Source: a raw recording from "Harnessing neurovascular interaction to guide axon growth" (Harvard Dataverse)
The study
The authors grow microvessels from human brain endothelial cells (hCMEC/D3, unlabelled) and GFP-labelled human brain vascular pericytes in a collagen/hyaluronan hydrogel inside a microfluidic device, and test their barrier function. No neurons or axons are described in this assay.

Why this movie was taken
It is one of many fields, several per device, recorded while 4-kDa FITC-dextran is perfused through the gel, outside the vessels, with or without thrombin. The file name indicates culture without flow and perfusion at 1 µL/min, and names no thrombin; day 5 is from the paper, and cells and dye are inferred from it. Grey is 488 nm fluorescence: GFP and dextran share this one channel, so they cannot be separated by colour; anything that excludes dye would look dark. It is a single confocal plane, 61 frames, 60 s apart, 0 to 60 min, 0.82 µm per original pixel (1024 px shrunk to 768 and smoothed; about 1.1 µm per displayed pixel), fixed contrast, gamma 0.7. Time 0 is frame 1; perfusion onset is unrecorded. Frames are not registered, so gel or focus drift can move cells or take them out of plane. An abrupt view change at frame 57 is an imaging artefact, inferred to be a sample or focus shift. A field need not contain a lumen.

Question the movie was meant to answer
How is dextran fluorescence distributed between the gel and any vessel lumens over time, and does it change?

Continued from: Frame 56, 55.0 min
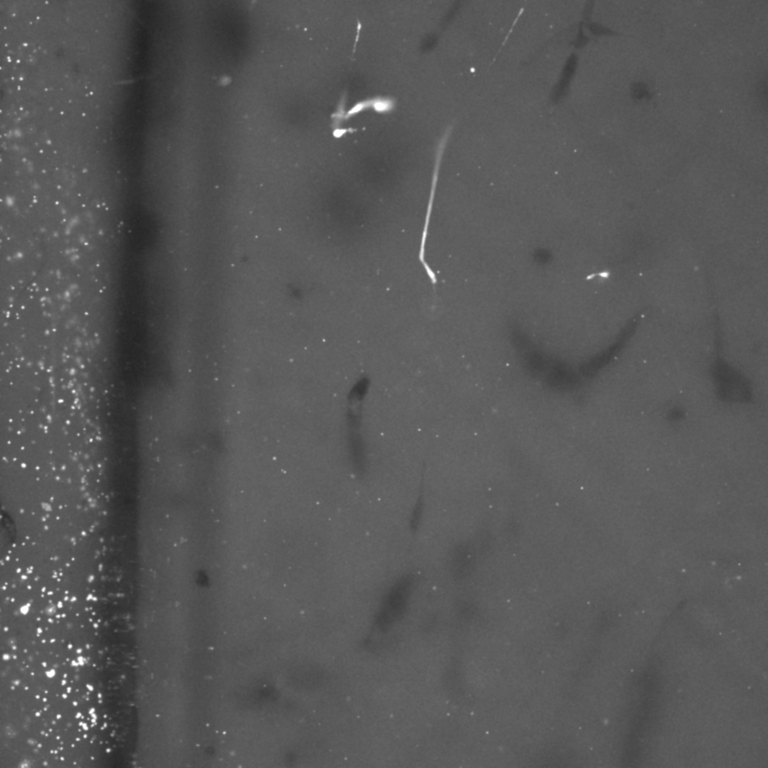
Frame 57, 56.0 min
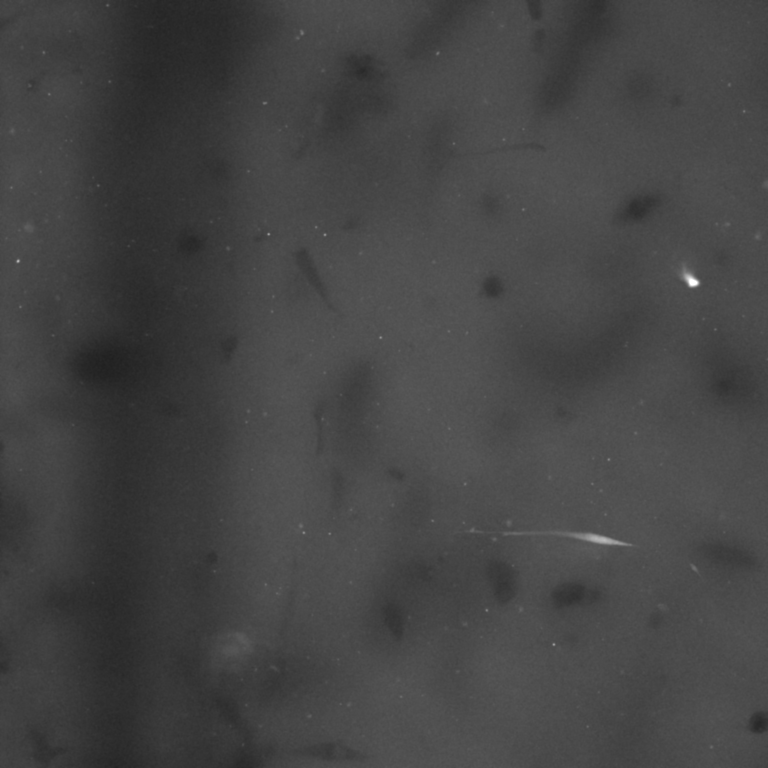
The cells did not rearrange within this minute; the focus most likely jumped to another depth. The arc, the triangular patch and the elongated patch leave broad, blurred shadows near their former places, so the view moved little sideways. The long pericyte's disappearance is therefore not death or retraction, and the dimmer gel cannot be read as dextran loss.

The new plane shows other cells in dye-filled gel. One bright spindle with a long, thin process is probably another pericyte, spread along the matrix. Many compact or slender dark shapes are probably unlabelled cells excluding dextran; none encloses a resolvable lumen, so junctions remain untested here too.

Nearly all the strip particles are gone from view, which supports their having lodged on a surface near the old plane. The band is now a wide, soft shadow, and dark cell-like shapes lie beyond it, so my reading of the strip as an open supply channel weakens further: gel may extend there at this depth.

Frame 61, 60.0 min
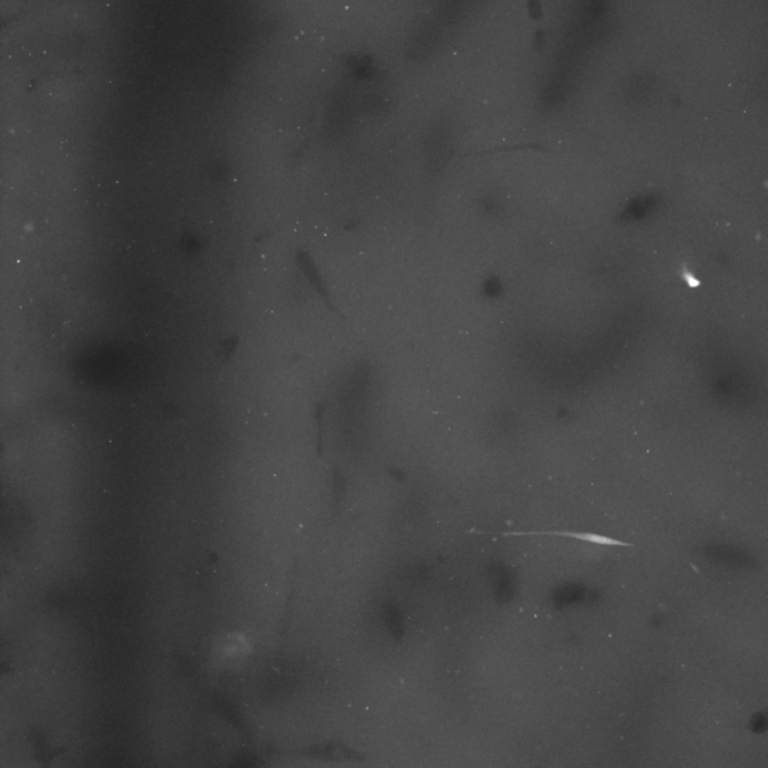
Fluid is probably still moving through the gel while its cells stay anchored. Below the spindle-shaped presumed pericyte, two specks can be matched from minute to minute and both travel away from the band, each by roughly 50–60 µm in four minutes. Other moving specks at this depth show the same bias in direction. Random motion of micrometre-sized particles would rarely carry them so far the same way, so interstitial flow is likelier; it runs in the direction already seen in the earlier plane. The two specks advance in uneven steps, as if slowed at times by the matrix. Specks beside the pericyte's thin process stay put, probably caught in matrix or on the cell.

That pericyte keeps its shape, and the slender and compact dark shapes keep their outlines, as expected if intact unlabelled cells exclude dye. Dextran shows no clear rise at this depth.

Over the hour, then, the gel filled and levelled off around structures that stayed dark. With no lumen resolved at either depth, this field shows dye exclusion but cannot report endothelial barrier function.

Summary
In this engineered brain tissue, presumed GFP-expressing pericytes and unlabelled cells, probably endothelial, sit in a gel receiving 4-kDa dextran from outside any vessels. At 0 min the gel was only faintly fluorescent. It brightened fastest between 2 and 6 min, reaching about half its final level, then ever more slowly, and was nearly steady by 45 min. At 3 min the gel beside the dark band briefly led the far side; by 4 min that difference had almost gone, too fast for diffusion alone across the field. Flow through the gel, or dye from above and below, probably helped. As the gel brightened, an arc and triangular, elongated and branched structures stayed darker; from about 5 min the arc held near two-thirds of the gel's brightness, as intact cells excluding dextran would.

Particles collected beyond the dark band, fastest between 2 and 5 min, and many lodged there. The lower part of that strip filled late, matching the gel only at about 37 min, so it is probably a poorly connected pocket beside a device wall rather than the supply channel. Fine specks in the gel increased after about 13 min, and those that moved travelled mostly away from the band. The presumed pericytes kept their positions; their gradual dimming and changing outlines fit focus drift better than remodelling. The jump at 56 min exposed another depth, where a different presumed pericyte and more dark cells lay in dye-filled gel to 60 min. Another field of this device jumped at the same time, so the cause was not biological.

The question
The movie answers this partly. Dextran spread widely through the gel, rising steeply from 2 to 6 min, by a further half or more to 29 min, by roughly another tenth to 45 min, and not measurably after that. Presumed cells stayed dark throughout, most clearly at 29 and 53 min. Brightness after 56 min belongs to another depth and cannot extend that time course.

The lumen part is not answered. No dark or bright interior with a resolvable wall appears at either depth; the space inside the arc brightens with the gel, and the pocket in the elongated patch rises in step with it, only slightly darker. Dark cell bodies show dye exclusion, not junction tightness, and GFP sharing the channel prevents absolute dextran measurement. Endothelial permeability therefore cannot be judged.

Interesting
1. The presumed pericytes lie largely apart from the dark structures in these planes. They may not have been recruited to endothelial cords, or contact may lie out of plane. Confidence is low; z-stacks with CD31 and a pericyte marker such as NG2 would test it.

2. Specks in the gel moved preferentially away from the band, at roughly 14 µm per minute between 45 and 55 min, and two did so over 50–60 µm between 56 and 60 min at the other depth, while many stayed put. Interstitial flow through an uneven matrix would do this, and in other cultures the strength of such flow affects microvessel growth [PMC6697031]. Confidence is fairly high for flow and its direction, but low for its true speed, since particles may lag the fluid. Tracking inert beads with perfusion on and off would test it.

3. The long cell's thin far process is beaded. Its swellings keep their places from 13 to 53 min, and some already show at 0 min, so they are probably existing unevenness that focus drift makes clearer, not damage arising during perfusion. Confidence is moderate; registered z-stacks with a membrane dye and a viability dye would test it.

